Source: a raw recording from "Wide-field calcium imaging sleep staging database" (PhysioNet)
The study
A collection of widefield GCaMP recordings from 12 mice, taken at 16.81 Hz, with each 10 s epoch scored by the authors as wake, NREM sleep, REM sleep or artefact. This is one recording of many, and nobody chose it for what it shows.

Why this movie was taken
It is one minute from mouse Ms3, excerpted to hold a change of state if there was one. The authors scored the first three 10 s epochs as awake and the last three as REM sleep; no stimulus is mentioned. The view is the whole dorsal cortex in one panel, with the front apparently up. Brightness is the GCaMP calcium signal as the authors processed it: mid-grey is baseline, white +1.5%, black -1.5%, and outside the brain is black. One contrast is used for the whole movie. It runs 0 to 60 s in 504 frames, each the mean of 2 (about 0.12 s per frame); enlarged 4-fold, scale not recorded. Single cells are not resolved. The whole-brain mean appears to have been removed, so shared slow waves are hidden and regions can look opposed. Scoring is no finer than 10 s.

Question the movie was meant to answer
How is calcium activity distributed over the dorsal cortex through this minute, and does the pattern differ between the epochs scored awake and those scored REM sleep?

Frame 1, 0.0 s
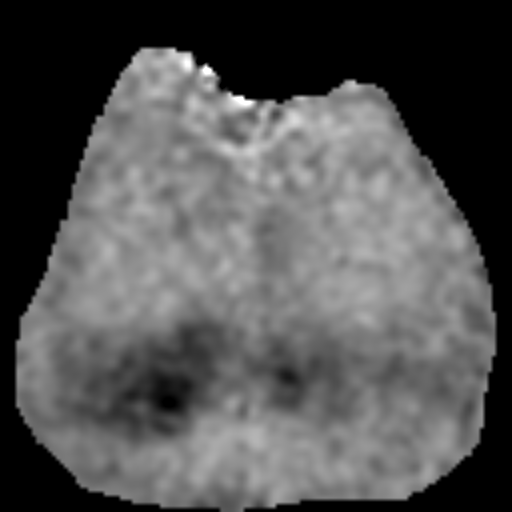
The system is the mouse dorsal cortex, both hemispheres side by side: frontal and motor areas in front, somatosensory areas behind and lateral to them, retrosplenial cortex along the posterior midline, and visual and parietal areas at the back. Calcium enters neurons as they spike and receive input, and GCaMP reports this as a pooled signal from many cells and their processes, slower than the spikes themselves. Callosal fibres and shared thalamic and neuromodulatory input normally make matching areas of the two hemispheres rise and fall together. In wakefulness, sensation, movement and arousal shape these patterns; in REM sleep, other work describes high cholinergic tone, low noradrenaline and an activated cortex largely cut off from the senses. The recording asks whether the regional pattern changes between the two states.

Now, in an epoch scored awake, posterior cortex is less active than the rest. GCaMP is low in a band across probable visual, parietal and retrosplenial areas, deepest in one hemisphere and weaker but roughly matched in the other, while frontal and somatosensory cortex sit near baseline. Visual drive may be low, but with the whole-brain mean removed, this is a relative deficit, not proof of silencing. The brightest flecks lie on the frontal edge, where vessels or the mask border could produce them.

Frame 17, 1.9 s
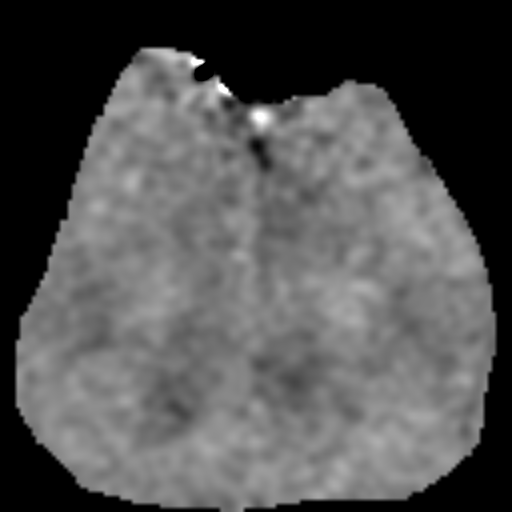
Posterior cortex switches in and out of its low state within fractions of a second rather than resting there. GCaMP over probable visual, parietal and retrosplenial areas stays low for about the first second, recovers nearly to baseline at 1.2–1.3 s, is at its lowest by 1.7 s (about -0.9%) and has mostly recovered now. Both hemispheres take part together, which favours shared thalamic or neuromodulatory input and callosal coupling over a local cause. Frontal-motor cortex moves the opposite way, by about 0.6% in one hemisphere at 1.7 s. Simple mean removal would lift the rest of the cortex by only about 0.1%, because the low area is a small part of the field, so much of this opposition probably reflects neurons.

Such quick recoveries weaken my suggestion of simply low visual drive. Posterior networks may instead be alternating between brief synchronous lulls and renewed firing. In awake mice, other work describes bouts near 5 Hz in visual and retrosplenial cortex (PMC12894671), but these dips are slower and irregular. The paired bright and dark spots at the frontal midline are probably vessel or movement effects, since they rearrange from moment to moment.

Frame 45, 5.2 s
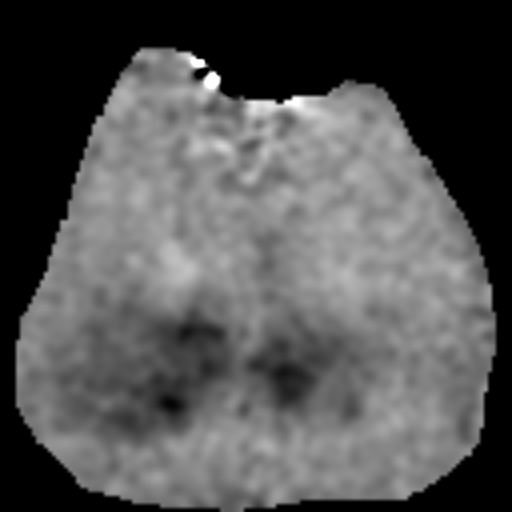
Posterior cortex is released for about a third of a second and then sinks back into its low state, still within an epoch scored awake. GCaMP over probable parietal, retrosplenial and medial visual areas is low at 2.5 s. By 3.0 s it is slightly above baseline in both hemispheres, and lateral visual cortex of the more affected side reaches about +0.45%. It is low again from 3.3 s and strongly reduced on both sides by now, though no deeper than the dip at 1.7 s. Motor cortex dips mildly at 3.0 s, mainly in one hemisphere, as the back rises, so lulls are not confined to the back. With the whole-brain mean removed, I can't say whether motor neurons quietened or simply missed a rise elsewhere.

Reversals within about half a second are faster than typical blood-volume changes, favouring neuronal calcium. Matched timing across the midline again suggests shared input, while unequal depth, often greater in one hemisphere, suggests local networks shape each lull. The darkest foci recur at the same sites, perhaps strongly recruited areas or vessels. Quiet wakefulness or drowsiness could underlie this, but behaviour is not shown.

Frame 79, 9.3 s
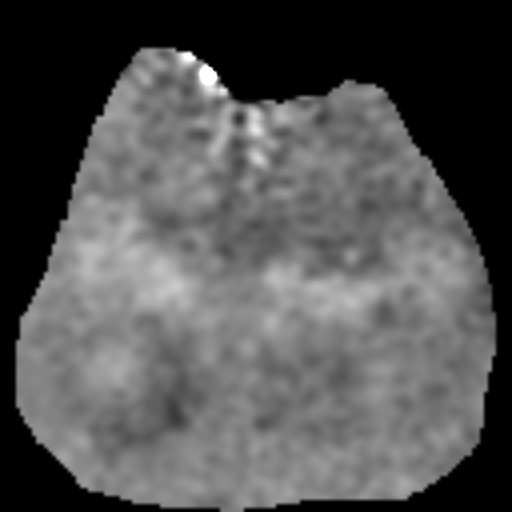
Somatosensory cortex gains activity relative to its neighbours while posterior cortex stays mostly in its lull, still within an epoch scored awake. GCaMP over probable parietal, retrosplenial and medial visual areas is deepest near 5.8 s, fluctuates without leaving the lull through 6–8 s, eases to 8.7 s and plunges again to about -0.9% at 9.0 s. It then jumps nearly to baseline by 9.3 s, apart from a remnant in one hemisphere. A bilateral band over probable limb and trunk somatosensory cortex is raised through much of 6–9 s, by up to about 0.5%, and motor cortex in front of it is slightly low at 9.3 s.

Mean removal alone would make this band highest when the posterior deficit is deepest. Instead it weakens at 7.5, 8.0 and 9.0 s, when the deficit deepens, so part of the rise is probably real somatosensory firing. Body movement or touch could drive both hemispheres, as could spontaneous thalamocortical input; no behaviour is shown to decide. The alternations are irregular and do not amount to a clear rhythm.

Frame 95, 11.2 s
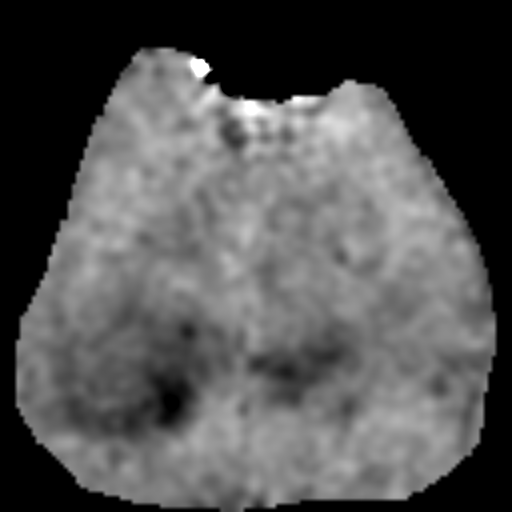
Posterior cortex returns to its low state as the somatosensory rise dies away, crossing into the second epoch scored awake. GCaMP over probable parietal, retrosplenial and medial visual areas falls again within 0.2 s of the 9.3 s release. It stays low apart from a brief easing near 10.5 s (about -0.25%), then deepens to about -0.75% at 11.1 s and remains low now, again more widely in one hemisphere. The most posterior cortex stays near baseline, so not all visual cortex takes part.

The motor dip largely lifts by 9.9 s, and the somatosensory band fades between about 10 and 11 s, even as the posterior deficit deepens. Mean removal alone would push the band the other way, which strengthens the case for a real somatosensory rise; a passing movement or touch is possible but unseen.

The low state now looks like the prevailing condition, with short interruptions, which fits a sustained drop in posterior drive with faster fluctuations on top. Nothing here yet marks a change of state.

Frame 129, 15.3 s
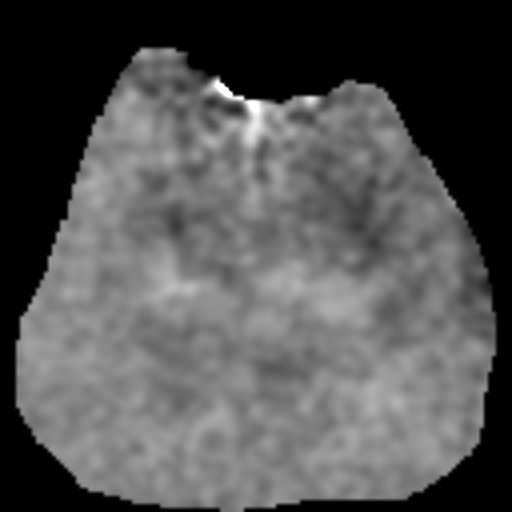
Posterior cortex sinks into its deepest lull so far and then comes out of it unevenly, still within the second epoch scored awake. GCaMP falls to about -1% at 13.6 s, over a broad area of probable visual and parietal cortex in one hemisphere but mostly a compact medial focus in the other. At 13.8–13.9 s the broadly affected hemisphere recovers almost to baseline while the other stays clearly low; both then drop again to about -0.8 to -0.9% before rising from 14.5 s to near baseline by 15.2–15.3 s. Shared timing but unequal extent and release again suggest common input shaped by local networks. Lateral visual cortex of the less affected side is meanwhile raised from 13.7 s, so visual areas are not all quiet together.

As the back recovers, probable motor cortex dips, more in one hemisphere, and a weak bilateral somatosensory band appears behind it, resembling 9.3 s. The motor dip is several times larger than simple mean removal would produce, and such removal would not by itself raise the somatosensory band. A recurring sensorimotor event, such as a small movement, is possible. Because these patterns recur within wake-scored time, they do not mark REM onset.

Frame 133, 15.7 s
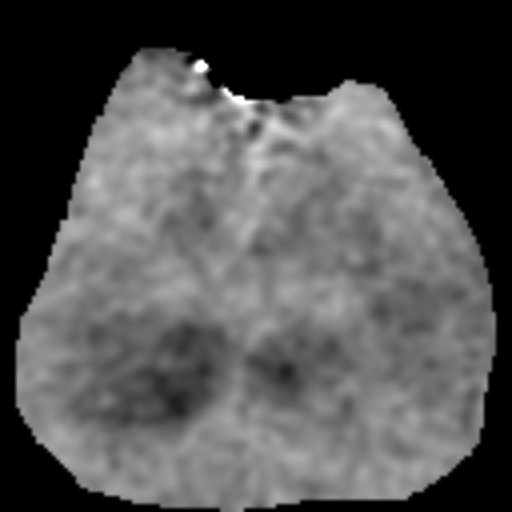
Posterior cortex drops back into its low state within about 0.4 s, so the recovery at 15.3 s was a brief interruption. GCaMP falls first in compact medial foci, probably parietal or retrosplenial, in both hemispheres at 15.4 s. One focus eases at 15.5 s while the other persists. By 15.6 to 15.7 s the low area reaches laterally into probable visual cortex in one hemisphere but stays mostly medial in the other. This order could mean spread from medial networks, or shared withdrawal of drive that lateral areas follow later.

In the less affected hemisphere, lateral visual cortex is raised at 15.4 to 15.5 s and then fades, so local activity may be delaying or masking its lull. The somatosensory band peaks at 15.4 s and weakens as the posterior deficit deepens, again opposite to what mean removal alone would give. The motor dip eases. This is still wake-scored cortex, with no state change evident.

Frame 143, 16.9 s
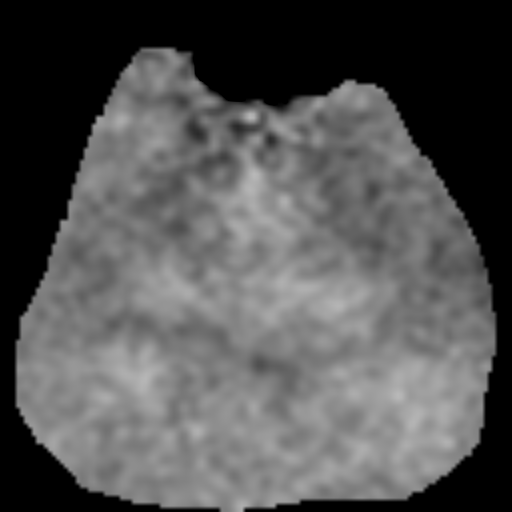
Posterior cortex flickers through the lull and then leaves it abruptly, still in the second epoch scored awake. GCaMP over probable visual, parietal and retrosplenial areas partly recovers at 16.0 to 16.1 s, falls at 16.3 s, eases at 16.6 s and is deep again at 16.7 s. By 16.9 s only a thin parietal-retrosplenial strip stays low, and lateral visual areas are slightly raised in both hemispheres. Dips about half a second apart suggest fast fluctuation within a longer lull, but they are too few and irregular to give a frequency.

On release, lateral frontal and motor cortex dips and the somatosensory band rises weakly, as at 9.3 and 15.3 s. This repeated pairing makes spontaneous switching between network patterns as plausible as separate movements. Motor signal falls by 0.2 to 0.5%, whereas simple mean removal would shift it by less than 0.1%, so front and back probably do change in opposite directions.

The anterior midline brightens from 16.0 to 16.7 s, then fades. Its narrow streak follows the probable line of the sagittal sinus, so vessel or movement signal is likelier than medial frontal firing.

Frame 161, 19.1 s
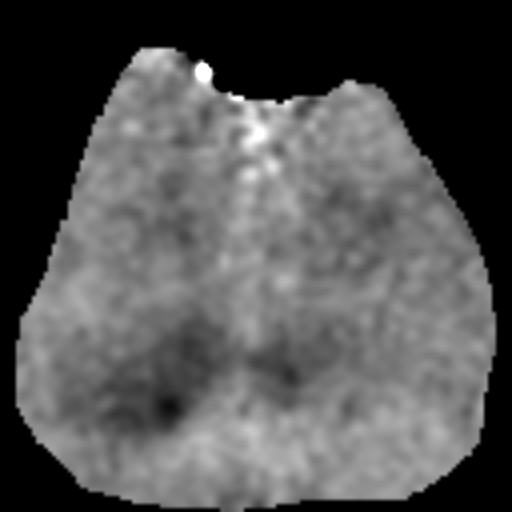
Posterior cortex stays largely released from its lull for over a second, then slides back into it, still in the second epoch scored awake. GCaMP over probable visual and parietal areas is near or slightly above baseline at 16.9 to 17.7 s, although the medial focus of the less affected hemisphere stays partly low near 17.1 s. A somatosensory rise at 17.3 s is brief.

Medial areas of the two hemispheres return together: both are mildly low near 18.0 to 18.2 s, ease at 18.3 s, fall to about -0.3% by 18.7 s and are deepest now. That shared timing favours common input, while the wider spread into visual cortex on one side again points to local networks setting extent. The most posterior cortex is again spared.

The somatosensory band is raised again from about 18.2 s, when motor cortex in front of it is low, and motor cortex is still mildly low now alongside the deep posterior deficit. Mean removal would push motor cortex upward here, so some motor dips probably reflect real quietening. The frontal midline flicker still looks vascular or movement-related.

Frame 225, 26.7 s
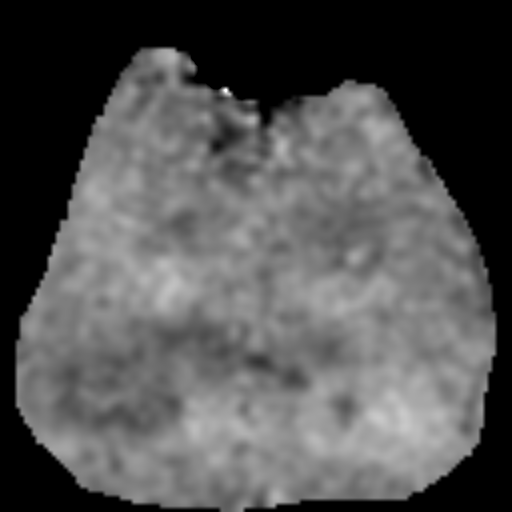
Posterior cortex remains in its low state for most of this interval, now into the third epoch scored awake, while visual cortex outside the lull becomes more active. GCaMP over probable parietal, retrosplenial and medial visual areas is briefly released at 19.6 s and partly at 20.6 s. It is deep in both hemispheres near 21.0 to 21.5 s and again near 24 to 25.2 s, reaching about -1% in one medial focus. By 25.4 s the deficit is strongest in a medial parietal-retrosplenial strip, medial visual cortex of the more affected hemisphere has returned to baseline, and the lull is weaker overall now. Visual and medial networks therefore probably leave the lull separately.

Lateral visual cortex of the less affected hemisphere, near baseline at the start of the minute, is above baseline in most frames from about 21.5 s, often by 0.3 to 0.7%. Its steady rise within wake-scored time means that raised visual activity alone does not mark REM.

Somatosensory cortex is raised at 21.6 and 25.4 s while the posterior deficit persists, so its rise is not tied to release; mean removal may contribute slightly. Direct passage from wake to REM is uncommon in mice (PMC7758068), so drowsiness is possible, but this pattern alone does not show it.

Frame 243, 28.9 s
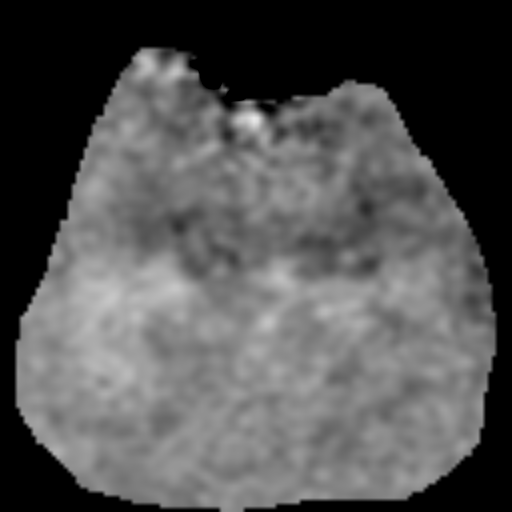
Posterior cortex leaves its low state in jumps that carry it briefly above baseline, and the deficit shifts forward into motor cortex, still in the last epoch scored awake. GCaMP over probable parietal, retrosplenial and medial visual areas is nearly recovered at 27.1 s, low again at 27.4 s, raised by about 0.2% at 27.6 to 27.8 s, mildly low at 28.2 s, raised once more at 28.7 to 28.8 s and near baseline at 28.9 s. Lateral frontal and motor cortex dips in both hemispheres at 27.8 s, eases at 28.1 s, then dips again, extending medially by 28.5 to 28.9 s.

The motor deficit now stops sharply where raised somatosensory cortex begins, so areal circuits, perhaps through their separate thalamic inputs, probably shape it. Motor dips of 0.3 to 0.5% coincide with the posterior peaks and far exceed what simple mean removal would add, so front and back probably do alternate, though too few times to establish a rhythm. At 28.5 s both are low around a raised somatosensory band, so a simple two-way switch is incomplete. Similar motor dips accompanied earlier wake releases, so this is not a REM marker.

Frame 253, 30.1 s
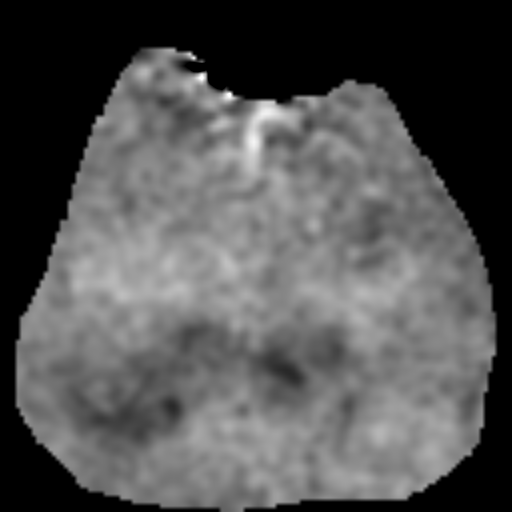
The deficit passes back from motor to posterior cortex over about a second, by overlap rather than a clean swap, as the recording crosses into the first epoch scored REM sleep. GCaMP over probable visual, parietal and retrosplenial areas dips at 29.1 s, eases by 29.5 s, falls again at 29.7 s and is moderately low now, about -0.3 to -0.4% medially and so shallower than most wake lulls. Motor cortex stays low in both hemispheres to 29.4 s, more in one, then largely recovers by 29.8 s. Both regions are low together at 29.2 and 29.7 s, so opposition created by mean removal is not the whole story; partly independent inputs to front and back are likely.

The posterior lull returns in its wake form: wide in one hemisphere, medial in the other, with somatosensory cortex raised in front. Nothing reorganises at the boundary. Scores are 10 s coarse, so the true transition may lie elsewhere, or the removed global signal may carry it.

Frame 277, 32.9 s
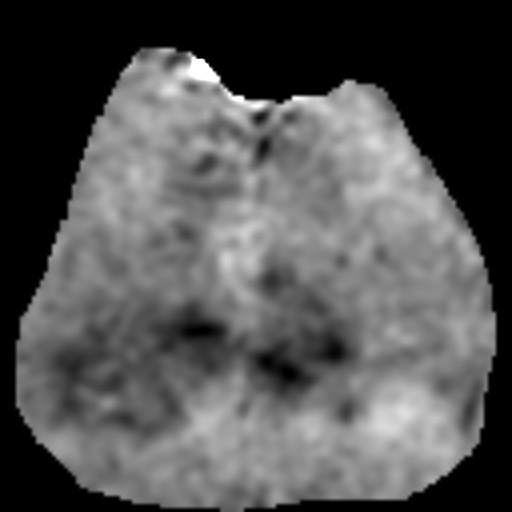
Posterior cortex deepens its medial lull within the first epoch scored REM sleep, and a new midline signal appears in front of it. GCaMP over probable parietal and retrosplenial cortex is low in every sampled frame and, from 31.8 s, sinks into compact medial foci in both hemispheres, briefly reaching about -1% in one. The somatosensory band, still raised in one hemisphere at 31.5 s, fades to baseline. Lateral visual cortex of the less affected hemisphere, near baseline at 30 s, climbs back to 0.4–0.7%, a level it had already reached in wake-scored time. Midline cortex, probably medial motor or cingulate, rises from 31.8 s and stays up, while a sharp dark focus beside it deepens from about 30.5 s.

Mean removal could lift all other areas slightly, but not these selectively. Other work describes visual and retrosplenial activation in REM sleep (PMC9653484), which this medial deficit does not match. Blood volume rises over tens of seconds in REM sleep (PMC7758068), so the midline pair and the sharp, deepening foci could include vessel absorption that was not corrected. The midline pair is the clearest new feature after the scored boundary; the lull and the visual rise are not new.

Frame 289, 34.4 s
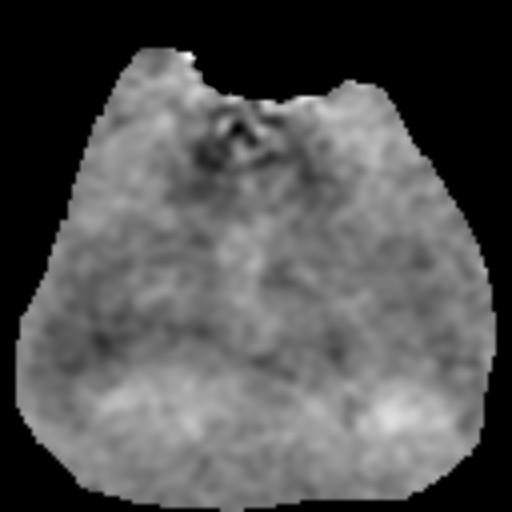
Posterior cortex releases its medial lull and visual cortex becomes active in both hemispheres, within the first epoch scored REM sleep. GCaMP in the parietal-retrosplenial foci eases at 33.4 to 33.6 s, deepens again at 33.9 s and has nearly recovered by 34.4 s. That half-second recovery is too fast for blood volume, so my vascular explanation for these foci is now weaker.

Visual cortex of the less affected hemisphere stays raised throughout; the other side, low until 33.9 s, joins it by 34.4 s, leaving a deficit farther forward and lateral. Medial frontal-motor cortex dips on both sides from 34.1 s, as in wake releases, but the somatosensory band does not rise with it. Visual networks driven from within while body input is reduced would fit REM sleep, but this is one release, and mean removal may contribute slightly to the motor dip.

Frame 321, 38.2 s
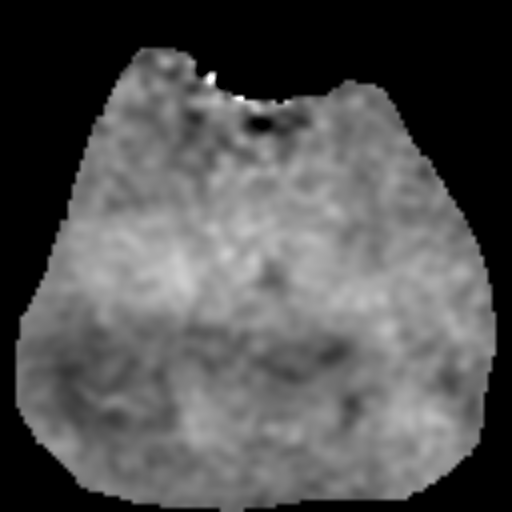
Visual cortex holds its raised activity for about two and a half seconds before part of the wake-like posterior lull returns, all within the first epoch scored REM sleep. GCaMP stays 0.5 to 0.7% above baseline over lateral visual cortex of the less affected hemisphere to 36.4 s. Medial visual areas on both sides are raised by about 0.3%, but lateral visual cortex of the other hemisphere is only just above baseline and falls below it from 36.9 s. So this is more than a single brief release, though strongly one-sided. In front, a band over probable parietal and posterior somatosensory cortex deepens by 35.0 s, most on the less visually active side, and then eases; the medial parietal-retrosplenial deficit persists at about -0.3%.

Visual activity beside a somatosensory-parietal deficit differs from most of the wake-scored time. In other mice REM sleep favours occipital activity with low sensorimotor activity (PMC9653484), and internal, brainstem-driven input could produce it, but mean removal prevents separating gain from loss.

By 37.6 s one hemisphere's lateral visual cortex has dropped while the other's stays mildly raised, and somatosensory cortex rises by 38.2 s, most on the low side. Twitch feedback or brief arousal is possible but unseen; the REM-scored pattern is evidently not fixed.

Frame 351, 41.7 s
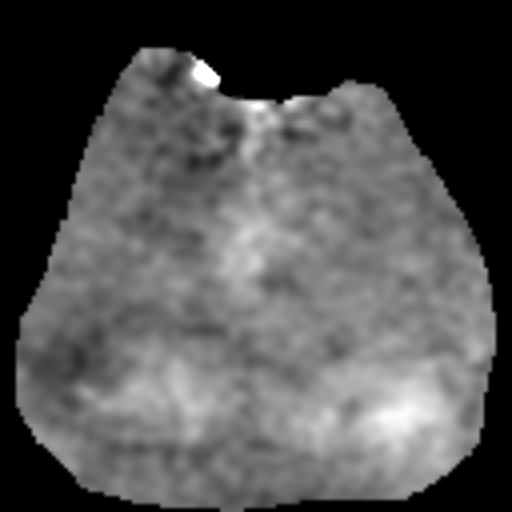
Visual cortex switches back into its raised state in both hemispheres, now in the second epoch scored REM sleep. Before that the two sides differ, as they have for much of the minute: in the more affected hemisphere, GCaMP over probable lateral visual and parietal areas stays low and deepens by 41.2 s. On the other side lateral visual cortex is already above baseline, dipping only near 39.7 to 40.0 s, and its medial deficit eases after 40.0 s. The switch itself is abrupt and shared. At about 41.4 to 41.6 s the low side's posterior visual cortex jumps from -0.4% to +0.2% while the other side brightens to about +0.9%, leaving a lateral remnant of the lull.

The recurrence strengthens the link between REM scoring and visual activation. Lifting a large deficit would, through mean removal, push other areas down, yet the already raised visual cortex brightens further, so some real gain is likely. A common internal drive reaching hemispheres that start from different local states could explain this. The somatosensory band falls to baseline at the same moment instead of rising, unlike most wake releases, while frontal-motor cortex dips mainly on the low side.

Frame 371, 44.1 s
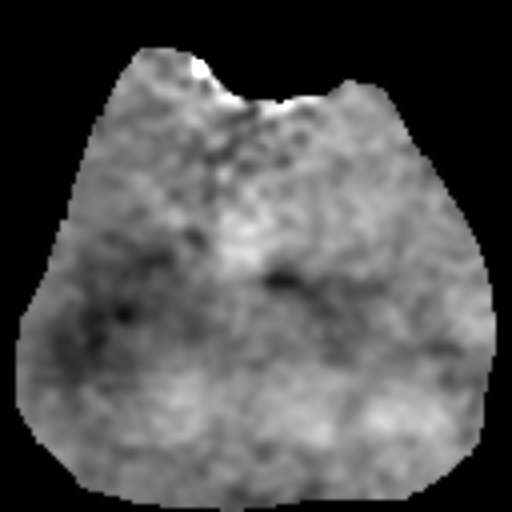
Visual cortex stays raised in both hemispheres for over two seconds while somatosensory cortex quietens in front of it, repeating the 35 s pattern more strongly within the second epoch scored REM sleep. GCaMP is highest in lateral visual cortex of the less affected hemisphere until about 42.5 s. Activity then shifts to paired medial visual patches, which climb from 0.5% to 0.7–0.85% by 43.5 s, so the active network changes rather than simply switching on.

The lateral deficit I called a remnant of the lull instead grows, spreading forward and medially over probable somatosensory cortex to about -0.6% by 44 s; a weaker band forms opposite. The medial patches rise as this deepens while lateral visual signal falls. Simple mean removal would shift all areas alike, so it cannot select the somatosensory cortex, and real quietening there is likely. Reduced body input with internally driven visual activity would fit REM sleep. Midline motor-cingulate cortex remains raised, but the sharp dark focus beside it may be a vessel.

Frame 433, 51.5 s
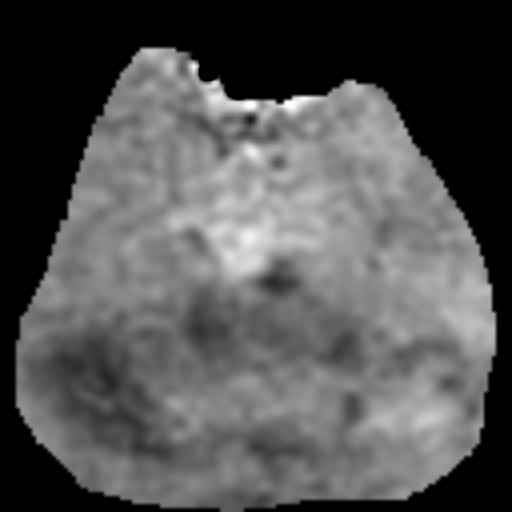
Visual cortex sustains its medial activity for about seven seconds in all, then the raised state lapses as the recording enters the last REM-scored epoch. GCaMP in the paired medial visual patches is high on both sides at 45.3 s, still raised at 48 s, and near baseline by 51.5 s. The hemispheres differ laterally for most of this time. In the more affected hemisphere, lateral visual cortex slips below baseline from about 45 s and deepens to about -0.5% by 49 s, while the other side's stays raised. The somatosensory deficit in front, about -0.4 to -0.6%, withdraws only from 49 to 50.5 s, so by 51.5 s the remaining deficit is lateral visual and parietal, with weak medial parietal-retrosplenial foci.

A deficit whose parts recover at different times suggests regional drives that differ between hemispheres, rather than a fixed REM map. Mean removal prevents separating gain from loss.

Midline motor-cingulate cortex stays raised and the dark focus beside it low while other areas fluctuate. This steadiness, with a sharp, branching dark line, makes a slow blood-volume contribution plausible there.

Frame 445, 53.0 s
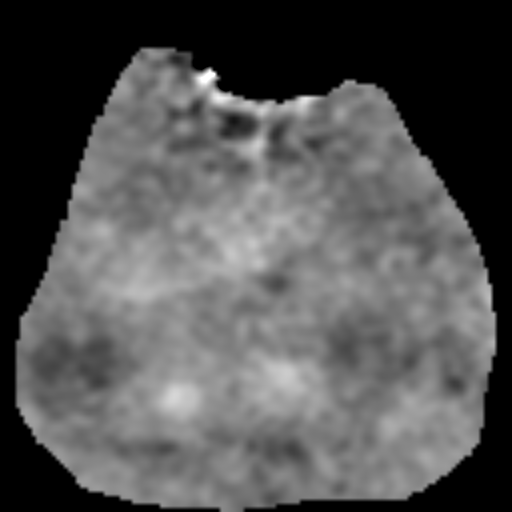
Posterior cortex comes out of its remaining lull as medial visual or retrosplenial activity returns, within the last REM-scored epoch. GCaMP in medial parietal-retrosplenial cortex eases from about 52.5 s, and medial patches rise on both sides between 52.7 and 53.0 s, further in the usually more affected hemisphere, resembling the paired patches near 43 s. Over the same half second that hemisphere's lateral visual cortex, low for most of the recording, climbs from -0.5% to about -0.1%, leaving a compact lateral deficit, while somatosensory cortex in front of it rises. In the other hemisphere, the parietal deficit broadens and lateral visual cortex loses some of its raised signal. Common drive probably engages the medial network while local circuits set each side's lateral response. The one-sided somatosensory rise resembles wake releases, so it does not separate the states.

Midline motor-cingulate signal flickers down for a frame or two, while the dark focus beside it fades gradually over nearly a second. Their mismatched timing gives little ground for a shared neuronal change; vessel signal or slight brain movement remains possible.

